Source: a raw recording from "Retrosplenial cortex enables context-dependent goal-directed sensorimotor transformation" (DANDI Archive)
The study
Thirsty head-fixed mice learn to lick for water within 1 s of a 3 ms single-whisker deflection, but only in one of two background noises, alternating every 20 trials. Licking after a 10 ms tone is always rewarded. The authors ask how context changes the flow of cortical activity from sensation to movement.

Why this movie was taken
It is one of many task recordings, from calcium-indicator mice and calcium-insensitive controls; this excerpt was not chosen for its content. Awake mouse PB188, jRGECO1a (mouse line inferred): brighter means more neuronal population calcium, but blood volume also alters brightness. One widefield dF/F panel of left dorsal cortex through the skull, without single-cell resolution; anterior right, lateral up, midline along the bottom. The top right corner is outside the brain and can flicker. Approximate positions (x, y, %): whisker S1 (36,42), whisker S2 (34,26), tongue/jaw S1 (61,41), whisker M1/M2 (70,81), retrosplenial (43,90). Pixels 27.8 µm; 0.15 s per frame (15 raw frames averaged), 0-29.85 s; each pixel's 25th percentile subtracted; no haemodynamic correction applied here. Events: whisker at 2.9 s (pink noise, rewarded; lick ~3.3 s, water) and 11.4 s (lick ~11.7 s, water); no-stimulus trial 18.1 s, no lick; whisker 28.0 s (brown noise, unrewarded), no lick. Other movements are not listed.

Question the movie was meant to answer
Where and when does cortical signal change around each event, and does it differ between trial types?

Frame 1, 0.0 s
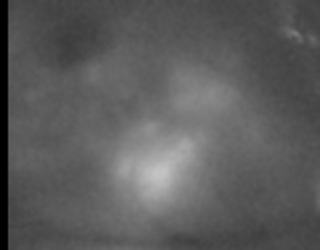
The left dorsal cortex of an awake mouse is already active 2.9 s before any whisker stimulus. The signal is highest in a patch medial and anterior to whisker S1, with an arm reaching anterolaterally, probably limb and trunk sensorimotor cortex judging from its place in the map. Tongue/jaw S1 shows a weaker rise, while whisker S1, whisker S2, whisker M1/M2 and retrosplenial cortex stay close to the field average, which is itself slightly raised. A body-part pattern like this suggests a limb or postural movement, perhaps with some mouth movement, but behaviour is not shown and a spontaneous cortical event could look similar.

jRGECO1a brightens when calcium enters spiking neurons, so each region reports summed population activity, including neuropil; uncorrected blood volume can shift it too. In the mouse whisker system, a deflection reaches contralateral S1 through brainstem and thalamus within milliseconds, then S2 and whisker motor cortex; licking engages tongue/jaw areas. At 0.15 s per frame, much of that order will merge.

The coming trials ask whether noise context alters this spread: the same deflection should lead to licking in pink noise and be withheld in brown. Ongoing activity like this is the background against which those responses must be judged.

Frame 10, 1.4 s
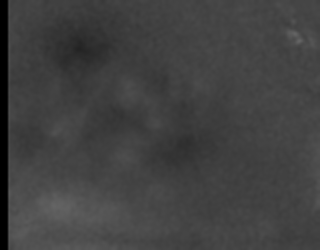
The spontaneous limb-and-trunk event is ending, and the cortex enters a quieter spell. It did not fade smoothly: sensorimotor cortex dimmed until about 0.5 s, brightened again within a single 0.15 s step, then declined over the next 0.6 s or so. A rise that quick, peaking in the same patch, suggests a second burst of firing, perhaps another limb movement. Blood volume usually changes more slowly, but retrosplenial cortex and the midline strip rose by about as much as limb cortex, roughly 2%, so motion or broad arousal probably shares in it. Tongue/jaw S1 mostly faded without a matching rebound.

A patch posterior to whisker S1, probably visual or parietal cortex, rose as the first burst waned and was nearly gone by 1.2 s; a weak posteromedial glow remains at 1.4 s. The anterior edge of the limb area is now darker than its surroundings, perhaps from reduced firing or from delayed blood inflow absorbing light. Whisker S1 and S2 show no strong activation.

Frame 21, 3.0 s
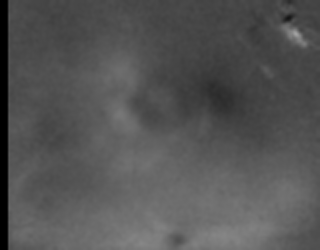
The cortex has now received the whisker stimulus: about 0.1 s after deflection, whisker S1 and S2 appear as two separate brighter patches, absent at 2.7 s. This fits thalamic input driving S1, with S2 recruited directly or through S1; one 0.15 s frame cannot order them. Medial cortex also brightens, including retrosplenial and whisker M1/M2, but so broadly that arousal, movement or rebound from a preceding dip probably contributes. Tongue/jaw S1 is not raised and its anterior edge is dark, so the pattern precedes the lick at about 3.3 s.

The lull before the stimulus was not flat. Around 2.0 s, cortex between whisker and tongue/jaw S1 and a posterior, probably visual, area fell well below baseline; the drop then extended to frontal cortex and largely recovered by 2.4 s. A second, shallower dip, deepest in the same whisker-to-tongue/jaw region, came at 2.9 s, in the frame that contains the deflection. Such quick dips and rebounds suggest brief, synchronised pauses in firing more than blood volume, though uncorrected motion or blood signals could add to them.

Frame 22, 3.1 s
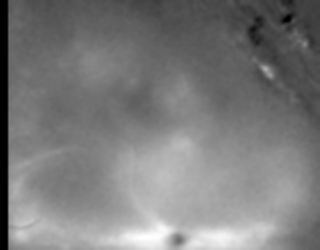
The cortex moves from a local whisker response to a broad, movement-like state just before the first lick at about 3.3 s. Within one 0.15 s step, medial limb and trunk sensorimotor cortex, whisker M1/M2, frontal cortex and retrosplenial cortex all rise strongly. A smaller patch brightens just posterior to tongue/jaw S1, and the dark zone at its anterior edge largely fills in, which fits the start of orofacial preparation or movement. Whisker S1 hardly gains while its surroundings rise, so it no longer stands out; a brighter area remains near S2, now reaching further posteriorly.

This sequence fits whisker input being passed on to motor networks, but limb or body movement starting with the lick probably adds to it, and this single trial cannot separate them. The intense midline strip and the thin curved lines that sharpen posteriorly look like vessels, so brain motion or blood signal probably inflates the medial rise.

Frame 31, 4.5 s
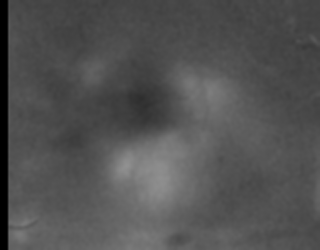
The cortex passes from the broad state around the first lick into activity confined to body-part areas. Tongue/jaw S1 strengthens along its posterior side by 3.6 s, and as the rest fades its signal extends anteriorly, still visible at 4.5 s; this fits sensory and motor activity from continued licking and drinking, though only the first lick is listed. Limb and trunk sensorimotor cortex surges to a sharp peak near 3.9 s, about 0.6 s after that lick, then loses more than half its signal by 4.5 s while remaining the brightest area, probably reflecting a limb or postural movement during drinking.

Whisker S1 instead looks darker than its neighbours from 3.3 s, most deeply toward its anterior border, while a small patch persists just posterior to S2. Its signal has mostly returned to about its pre-stimulus level rather than fallen below it, so this is mainly a brief sensory response ending while surrounding cortex stays raised. Inhibition may help to end the response, but the darkness alone does not show suppression.

Midline, frontal and retrosplenial signals collapse after 3.9 s, together with the vessel-like lines and outside-brain signals, strengthening the case that motion inflated the broad rise.

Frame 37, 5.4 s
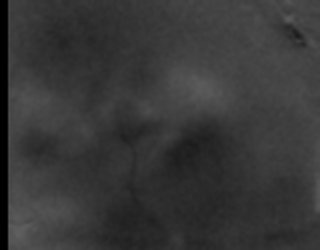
Activity linked to drinking is winding down, and blood volume now probably shapes part of the pattern. Limb and trunk sensorimotor cortex stays the brightest area until about 5.0 s, hindlimb and trunk cortex outlasting forelimb cortex, then sinks into its surroundings by 5.4 s. Firing has probably dropped as movement eased, with the indicator's decay smoothing the fall. Tongue/jaw S1 weakens too but still stands out, so some licking or mouth movement may continue. The patch posterior to S2 is gone by 5.1 s.

From 5.1 s most of the cortex darkens together, and a thin dark vessel, faint from about 4.8 s, stands out across limb cortex, running into the remaining dark wedge at the medial border of whisker S1. About 2 s after the first lick, this fits delayed blood inflow absorbing light, though reduced firing could add. A shadow medial to tongue/jaw S1 deepens too, and could be either. Elsewhere the whisker S1 darkness lifts, and cortex just anterior to it brightens briefly at 5.3 s, perhaps from whisker or face movement.

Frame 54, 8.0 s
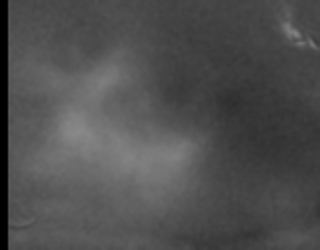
With no task event between 5.4 and 8.0 s, the cortex leaves the drinking state and moves into shifting spontaneous activity. Tongue/jaw S1 fades by 6.3 s, then turns darker than its surroundings within about 0.3 s, as expected if lick-related firing has stopped; blood inflow may deepen this but would usually develop more slowly. Posterior, probably visual, cortex brightens by 6.3 s; its lateral part then drops sharply by 7.0 s while activity persists toward parietal cortex.

A compact patch at the anterior edge of whisker S1, near S2, appears at about 6.5 s, and whisker S1 brightens widely by 6.8 s. At 7.2 s a dark ring surrounds a faint centre, and the compact patch flares again at 7.3–7.5 s alongside a faint rise near whisker M1/M2. Self-generated whisker or face movement could explain this without a deflection, and reversals this quick point to firing rather than blood. By 8.0 s that focus has gone, and a band runs from S2 through parietal to limb cortex around a dimmer whisker S1.

The shadow medial to tongue/jaw S1 had largely cleared by 5.8 s, which is quick for blood inflow; reduced firing or motion probably contributed more.

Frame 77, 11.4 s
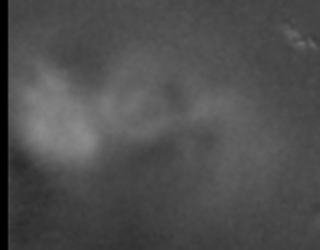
The cortex stays in spontaneous activity until the second whisker stimulus, with posterior areas now leading. By 8.6 s the limb-to-parietal band has gone and two strong foci appear, probably in primary visual cortex and a lateral higher visual area, with a weaker arm toward retrosplenial cortex. No visual event is listed, so internally generated activity, an arousal change, eye movement or stray light could explain it. The foci weaken over about 1.5 s, and part of visual cortex falls below its surroundings by 10.8 s, perhaps through reduced firing, delayed blood inflow or both.

A compact focus between whisker and tongue/jaw S1 flares at 9.2 s, fades, then returns more broadly at 10.8 s, possibly with face or forelimb movement.

At 11.4 s visual cortex is active again, and whisker S1 steps up by 1–2% while the field as a whole does not change. The step is centred where the first deflection had acted, and this frame includes the first 0.15 s or so after the deflection, so it is probably the start of the sensory response, without a distinct S2 patch yet. Ongoing activity remains possible. The deflection arrives at a posteriorly active cortex, unlike the first trial.

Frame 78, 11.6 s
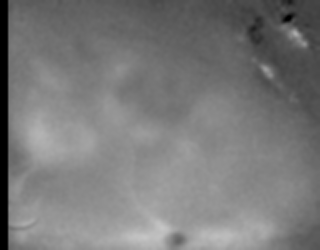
The cortex moves in one 0.15 s step from posterior-led activity to a broad state just after the second whisker deflection and before the listed lick at about 11.7 s. Small patches brighten near S2 and along the posterior and medial borders of whisker S1, which fits a continuing sensory response. Whisker S1 had already risen locally one step earlier; its further gain of about 2% is no larger than the field-wide rise, and cortex anterior to it stays relatively dark, so the response is less distinct than at 3.0 s.

Retrosplenial cortex, whisker M1/M2 and limb cortex gain most, and frontal cortex rises too, as at 3.1 s, whereas visual cortex, already active, gains less. Tongue/jaw S1 rises less than its surroundings. Whisker input recruiting motor networks, plus arousal and body movement starting before the lick, could explain this. The midline strip, sharpened vessels and shifting outside-brain signals recur, so motion probably inflates the medial rise again.

Both rewarded trials thus share a broad pre-lick rise despite different starting activity.

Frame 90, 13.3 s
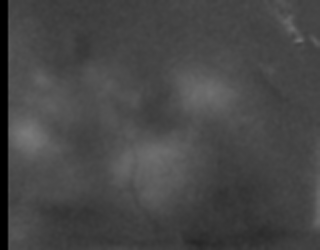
The cortex moves, as in the first rewarded trial, from a broad state around the lick into body-part activity. Tongue/jaw S1 brightens along its posterior side by 11.8 s, climbs to a peak near 12.5 s and falls steeply to 13.3 s, as expected from licking and drinking. Hindlimb, trunk and retrosplenial cortex peak first, near 11.7 s, together with the midline strip. Probable forelimb cortex then peaks sharply near 12.3–12.4 s, about 0.7 s after the lick. It fades sooner than its posteromedial neighbour, so by 13.1 s the strongest signal lies in hindlimb or trunk cortex, before dimming by 13.3 s. This suggests successive limb or postural movements rather than one uniform event.

Whisker S1's anterior part again looks dark within about 0.4 s of deflection while a small patch persists posterior to S2. As in the first trial, S1 has only returned to about its pre-stimulus level while its neighbours stay raised, so a brief sensory response explains it without active suppression.

The midline strip and outside-brain signals collapse together after 12.4 s, again implicating motion. The darker frontal and midline cortex at 13.3 s, with a dark vessel crossing limb cortex, fits delayed blood inflow plus falling activity.

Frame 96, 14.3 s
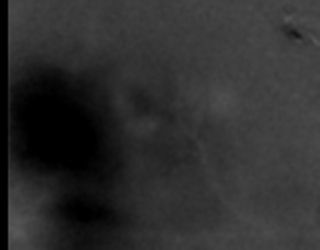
The posterior cortex swings abruptly into deep suppression as the drinking-related activity ends. Limb and trunk cortex shrinks to a small remnant by 14.0 s and then merges with its surroundings, while tongue/jaw S1 fades to a faint patch, probably because movement and licking ease. The lateral visual focus drops by 13.7 s. From 14.0 s the darkness spreads and deepens across visual cortex within about 0.3 s, with a separate lobe toward retrosplenial cortex, while the posteromedial corner is spared.

Its speed and patchy layout favour a synchronised pause in firing. The display bottoms out here, so the true depth is not shown, but it exceeds the earlier visual dips. Signals outside the brain barely change as it grows, giving little support for brain motion. A calcium-insensitive control mouse shows only smoother, field-wide swings with bright vessels, and other jRGECO1a recordings show similar brief visual dips, so blood volume or a shadow is a weak explanation.

Whisker S1 meanwhile produces a compact focus from 13.7 s, strongest at 14.0–14.1 s and mostly gone by 14.3 s. With no deflection listed, self-generated whisking or whisker contact is plausible.

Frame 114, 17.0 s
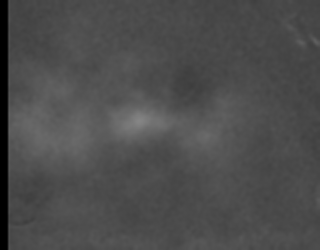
The visual and retrosplenial cortex enters a rapid alternation between deep silence and recovery, then returns to activity before the no-stimulus trial. Visual cortex lifts at 14.4 s, goes dark again by 14.6 s, and keeps reversing, with further dips near 14.9, 15.2–15.3 and 15.6 s, about one every 0.3 s. The retrosplenial lobe joins the deepest dips and rebounds above baseline between them at 15.5 s. Reversals this fast, confined to two linked areas, argue strongly for rhythmic firing and silence over blood volume or a shadow. Bouts of 5 Hz oscillation shared by visual and retrosplenial cortex occur spontaneously in awake mice [PMC12894671], and a rhythm of that kind is plausible; at 0.15 s per frame its true frequency could be higher than it looks here.

Most of this ends by 15.8 s, with a weaker lateral dip at 15.9–16.2 s, and a visual focus appears at 16.5 s, broadening by 17.0 s. Limb cortex dips briefly several times between 14.7 and 15.3 s, then shows a short burst at 16.2 s, perhaps a small movement.

Whisker S1 stays intermittently active through 15.6 s. At 16.1 s a dark band crosses its anterolateral part, but by 17.0 s its medial side holds the brightest focus, with a weaker one in probable forelimb cortex. Self-generated whisking with limb movement is plausible, since no deflection is listed.

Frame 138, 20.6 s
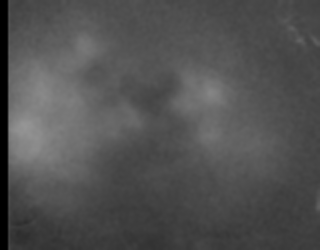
The no-stimulus trial passes without the broad cortical rise that preceded both licks. Before it, whisker S1 and the cortex anterior to it flare near 17.3 s and visual cortex near 17.6 s, then both collapse by 17.9 s. At the trial itself only limb and trunk cortex rises, faintly and for about 0.3 s. Through the following 1.5 s frontal cortex, whisker M1/M2 and tongue/jaw S1 stay low and the field average barely moves. This is consistent with the earlier broad rises depending on the stimulus or on the action and arousal around it.

Whisker S1 and the cortex just anterior to it keep a patchy focus from 18.5 to 20.0 s, perhaps through spontaneous whisking; focal S1 activity evidently does not require a deflection. Visual cortex forms a ring around a dark centre that is darkest near 19.7 s, suggesting local suppression, with blood inflow possibly adding.

By 20.6 s visual cortex has rebounded strongly, peaking near 20.4 s, joined by tongue/jaw S1, probable forelimb cortex and a posterolateral, perhaps auditory, patch, while central whisker S1 darkens. A face or limb movement without a listed lick is plausible; outside-brain signals stay steady, giving little sign of motion.

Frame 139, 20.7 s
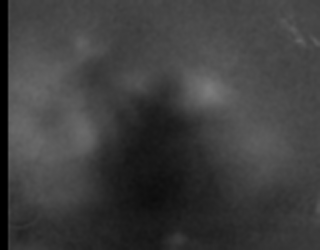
The limb and trunk cortex drops into suppression within one 0.15 s step, the deepest dip so far in its hindlimb and trunk part, though still shallower than the visual dips of 14–15.6 s; forelimb cortex had fallen further near 2.1 s. The dark zone spreads from the midline side near retrosplenial cortex, across medial sensorimotor cortex, to the gap between whisker and tongue/jaw S1, taking in the medial edge of whisker S1.

Tongue/jaw S1 stays active beside it, and a weaker frontal signal persists, so the silence is regional. Visual cortex loses its posterior peak but keeps a broad signal, with a new focus at its anteromedial edge.

A synchronised pause in firing, perhaps a local down state or inhibition around a face movement, is plausible. The onset seems too fast for blood volume alone, and outside-brain signals barely change, giving little support for motion.

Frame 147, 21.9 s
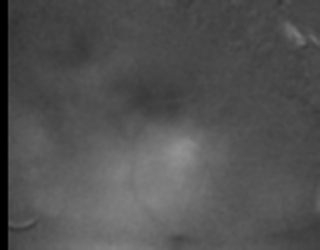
The cortex shifts its silence from limb to mouth cortex, then enters a movement-like state with no listed event. Limb and trunk suppression largely lifts by 20.9 s, while lateral visual cortex strengthens and a compact focus flares at 21.1 s between whisker and tongue/jaw S1. That focus is gone by 21.3 s, and tongue/jaw S1 goes deeply dark by 21.5 s, with an arm toward frontal cortex and a shallower drop across whisker S1. Visual cortex stays active until then but fades by 21.8 s, as the darkness lifts.

Silence following recent activity fits a travelling or sequential down state, perhaps with local inhibition; blood volume alone should not reverse this fast.

By 21.9 s, limb and trunk cortex surges within one step, with weaker retrosplenial and midline signal, probably marking limb or postural movement. Sharpened vessels and changing outside-brain signals imply that motion contributes. A broad medial rise, though less frontal here, therefore does not require a whisker stimulus.

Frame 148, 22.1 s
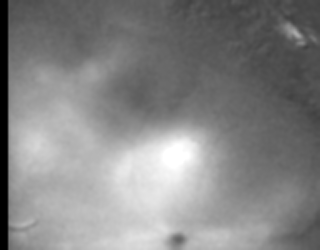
The cortex escalates within one 0.15 s step into a strong body-movement-like state with no listed event. Activity grows where it began at 21.9 s: a compact focus in probable forelimb cortex now saturates the display, and hindlimb and trunk cortex brighten behind it. Visual cortex rises almost as steeply as limb cortex, and retrosplenial and posterolateral cortex follow, with patches just posterior to S2, while whisker M1/M2 and medial frontal cortex gain less.

Tongue/jaw S1 gains only about 2%, less than the field as a whole, so a limb or postural movement with arousal fits better than licking. Such a quick rise favours firing over blood volume, but the bright midline strip and changing outside-brain signals suggest that motion inflates the medial part.

Anterior whisker S1 again looks dark beside its neighbours, as it did after both deflections, yet its own signal rises by about 2%. The contrast, and the patch posterior to S2, therefore appear without a deflection and need no suppression of S1: a broad or movement-related state that raises surrounding cortex more strongly is enough.

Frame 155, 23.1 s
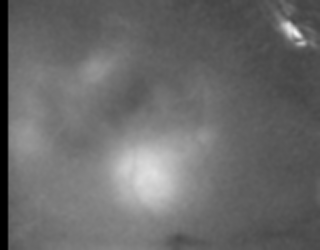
The cortex narrows its broad state into limb and trunk sensorimotor cortex, where forelimb activity fades first and hindlimb and trunk activity lasts. The probable forelimb focus, saturating the display, expands anterolaterally by 22.2 s and then declines, while the posteromedial part strengthens at 22.4 s. After dimming at 22.5 s, that part is brighter again at 22.7–22.8 s and still dominates as it fades at 23.1 s. A second burst of firing, perhaps from another step-like or postural movement, fits better than simple indicator decay.

Hindlimb cortex also outlasted forelimb cortex after both licks, so neither licking nor reward is needed for it; tongue/jaw S1 stays comparatively low here. The midline strip fades by 22.4 s while limb cortex stays intense, so motion alone cannot explain the limb signal.

Visual and retrosplenial cortex also subside, leaving a patch near posterior S2 that may reflect somatosensory feedback. Whisker S1's dark zone shrinks to an oblique band, but the area as a whole stays 2–3% above baseline, so it is moderately active rather than silent.

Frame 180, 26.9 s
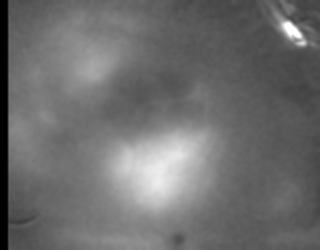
The limb and trunk sensorimotor cortex surges again and again after a brief lull, so the bout that began at 21.9 s has now lasted about 5 s. The signal sinks to its lowest near 23.5 s, then probable forelimb cortex leads at 23.7–23.9 s, hindlimb and trunk cortex at 24.3 s, and both are active by 24.9 s. Activity weakens at 25.6 s, especially in forelimb cortex, then peaks at 26.3–26.7 s and eases by 26.9 s. Repeated limb movement or struggling is plausible; the surges come at irregular intervals of roughly 0.5 to 1.5 s.

At 23.9 s frontal cortex, whisker M1/M2, tongue/jaw S1 and the midline strip also rise, almost matching the broad state just before the first lick. Outside-brain signals jump at the same moment, so motion shares in it, but an unlisted mouth movement is possible. Otherwise tongue/jaw S1 and anterior whisker S1 stay comparatively low, giving no sign of sustained licking.

The patch near posterior S2 strengthens by 26.3 s, perhaps from body feedback, although nearby auditory cortex could contribute. Limb activity persists when the midline dims at 25.6 s, so motion alone does not explain the bout.

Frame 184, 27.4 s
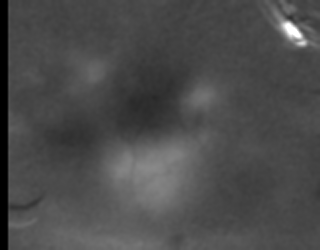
The limb and trunk sensorimotor cortex winds down about 0.6 s before the next whisker stimulus, ending the surge that peaked at 26.3–26.7 s. Its signal falls steeply until 27.2 s and then more slowly, fitting reduced firing smoothed by jRGECO1a decay, probably as movement eases. The whole cortex dims with it, which suggests waning arousal or motion signal too. A dark vessel line now shows across limb cortex, so delayed blood inflow may contribute.

Anterior whisker S1 and the cortex just beyond it sink below their surroundings from 27.3 s, reaching about 1% below baseline, and lateral visual cortex follows by 27.4 s. This quick, patchy darkening favours a local pause in firing over blood volume alone. A compact focus in tongue/jaw S1 holds up as its surroundings fall, perhaps with small mouth movements; no lick is listed.

The stimulus may therefore meet a quieter cortex, with part of whisker S1 suppressed.

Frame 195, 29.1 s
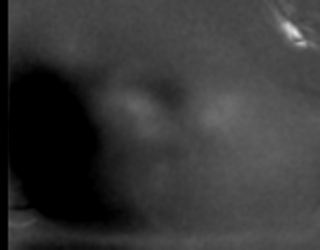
The whisker S1 answers the unrewarded deflection clearly, despite its suppression at 27.4 s, which had already lightened by 27.8 s. At 28.1 s, about 0.1 s after the stimulus, a distinct patch fills it, with S2 only faintly raised. One step later limb, frontal and whisker motor cortex brighten broadly, so a broad rise can follow a deflection without a lick; arousal or motion may contribute. It is weaker medially than in rewarded trials and largely fades by 28.5 s, and no limb surge appears about 1 s after the stimulus. The missing limb signal fits withheld licking, but one trial cannot assign this to noise context. Tongue/jaw S1, active beforehand, persists and spreads by 28.8 s, perhaps with small mouth movements, then drops by 29.1 s.

Visual cortex was darkening before the stimulus. It lifts partly during the broad rise, then stays at the display's lower limit until 29.1 s, while the retrosplenial lobe goes dark at 28.8 s, recovers and goes dark again at 29.1 s. That 0.3 s alternation repeats the pattern of 14–15.6 s and favours rhythmic, synchronised silence over a shadow or blood volume.

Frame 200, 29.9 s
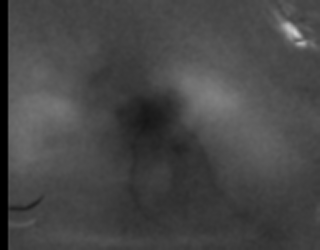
The visual cortex recovers from its deep silence within about 0.3 s, and suppression then appears in anterior whisker S1. By 29.3 s only lateral visual cortex stays dark, by 29.4 s it is back near baseline, and by 29.6 s posterior visual cortex is mildly active. So fast a reversal makes blood volume unlikely as the main cause; a synchronised pause followed by rebound fits better, and the silence gives way to activity in the same place.

Anterior whisker S1 darkens at 29.3 s, fires in a compact focus at 29.4 s, then goes deeply dark by 29.7 s. Brief self-generated whisking followed by local inhibition or a down state is plausible. As that darkness partly lifts at 29.9 s, tongue/jaw S1 brightens with an arm toward frontal cortex, perhaps a mouth movement; no lick is listed.

Limb cortex stays low, with dark vessels suggesting some blood inflow. Nearly 2 s after the unrewarded stimulus, the limb surge seen after both rewarded licks is still absent.

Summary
The dorsal cortex of this awake mouse combines sensory input with continuous self-generated activity, reported here as jRGECO1a population calcium plus uncorrected blood and motion signals. Limb and trunk cortex was active at 0.0 s, before any event. After the first rewarded deflection, whisker S1 and S2 brightened as separate patches (3.0 s), then medial, frontal and retrosplenial cortex rose broadly (3.1 s), before the lick. Tongue/jaw S1 and limb cortex followed, probably with drinking and body movement, and waned by 5.4 s. The second rewarded trial (11.4–13.3 s) resembled the first, with a fainter S1 step and no separate S2 patch before the broad rise. Between trials, cortex alternated between local activity and suppression: visual and retrosplenial cortex dipped repeatedly, about every 0.3 s, from 14.3 to 15.6 s, and limb cortex dipped at 20.7 s. A movement-like bout without a listed event filled 21.9–26.9 s, strongest in limb cortex. The unrewarded deflection again activated whisker S1 (28.1 s), but the broad rise was brief and no limb surge followed by 29.9 s.

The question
The movie answers partly. Whisker S1 rose locally within about 0.15 s of each deflection, in pink (3.0 s, probably 11.4 s) and brown noise (28.1 s). Broad medial and frontal activity came one frame later in each case. The rise averaged about 2% across the field in all three, but it lasted about 1 s and was followed by a limb surge in the rewarded trials (3.9, 12.3 s), and faded within about 0.3 s in the unrewarded one. The no-stimulus trial lacked it throughout. Sensory arrival thus looks shared, while later activity differs. Context, licking, reward and prior state cannot be separated with one unrewarded trial just after an unlisted bout. The limb surge is not a fixed part of a rewarded lick: two other rewarded licks of this mouse raised limb cortex at once, without a separate forelimb peak 0.6 s later. A calcium-insensitive control mouse showed a slow 1–2% rise across cortex and over 3% at the midline after a deflection without a lick, so late and medial signal here is partly blood or motion. At 0.15 s per frame, S1 and S2 cannot be ordered.

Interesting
1. Visual and retrosplenial cortex alternated between deep silence and recovery about every 0.3 s (14.3–15.6 s), and the retrosplenial part again at 28.8–29.1 s. Such dips are absent from the one control recording examined but occur in the other jRGECO1a recordings. They could be the 5 Hz visual–retrosplenial oscillation described in awake mice [PMC12894671], seen through slow sampling. Confidence in a neuronal cause is moderate to high, in the rhythm's true frequency low. Unaveraged frames, electrodes and pupil video would test it.

2. Hindlimb and trunk activity outlasted forelimb activity after both licks (3.9–4.8, 12.3–13.1 s) and without any listed lick (22.1–23.1, 23.9–24.4, 24.9–25.6 s). A stereotyped postural movement could produce this. It is not a simple sweep from forelimb to hindlimb, since hindlimb cortex also peaked earlier, at 11.7 s. Confidence in the pattern is moderate, in its cause low. Limb tracking aligned with motion-corrected imaging, with limb areas mapped by touch, would test it.

3. Anterior whisker S1 looked dark after both rewarded deflections and at 22.1 s, yet its signal stayed at or above its earlier level while neighbours rose more. This is a brief sensory response beside a broad state, unlike the true dips below baseline at 21.4 and 29.7 s. Confidence is moderate for the distinction, low for the mechanism of the dips. Recording interneurons and whisker motion, with haemodynamic correction, would test it.

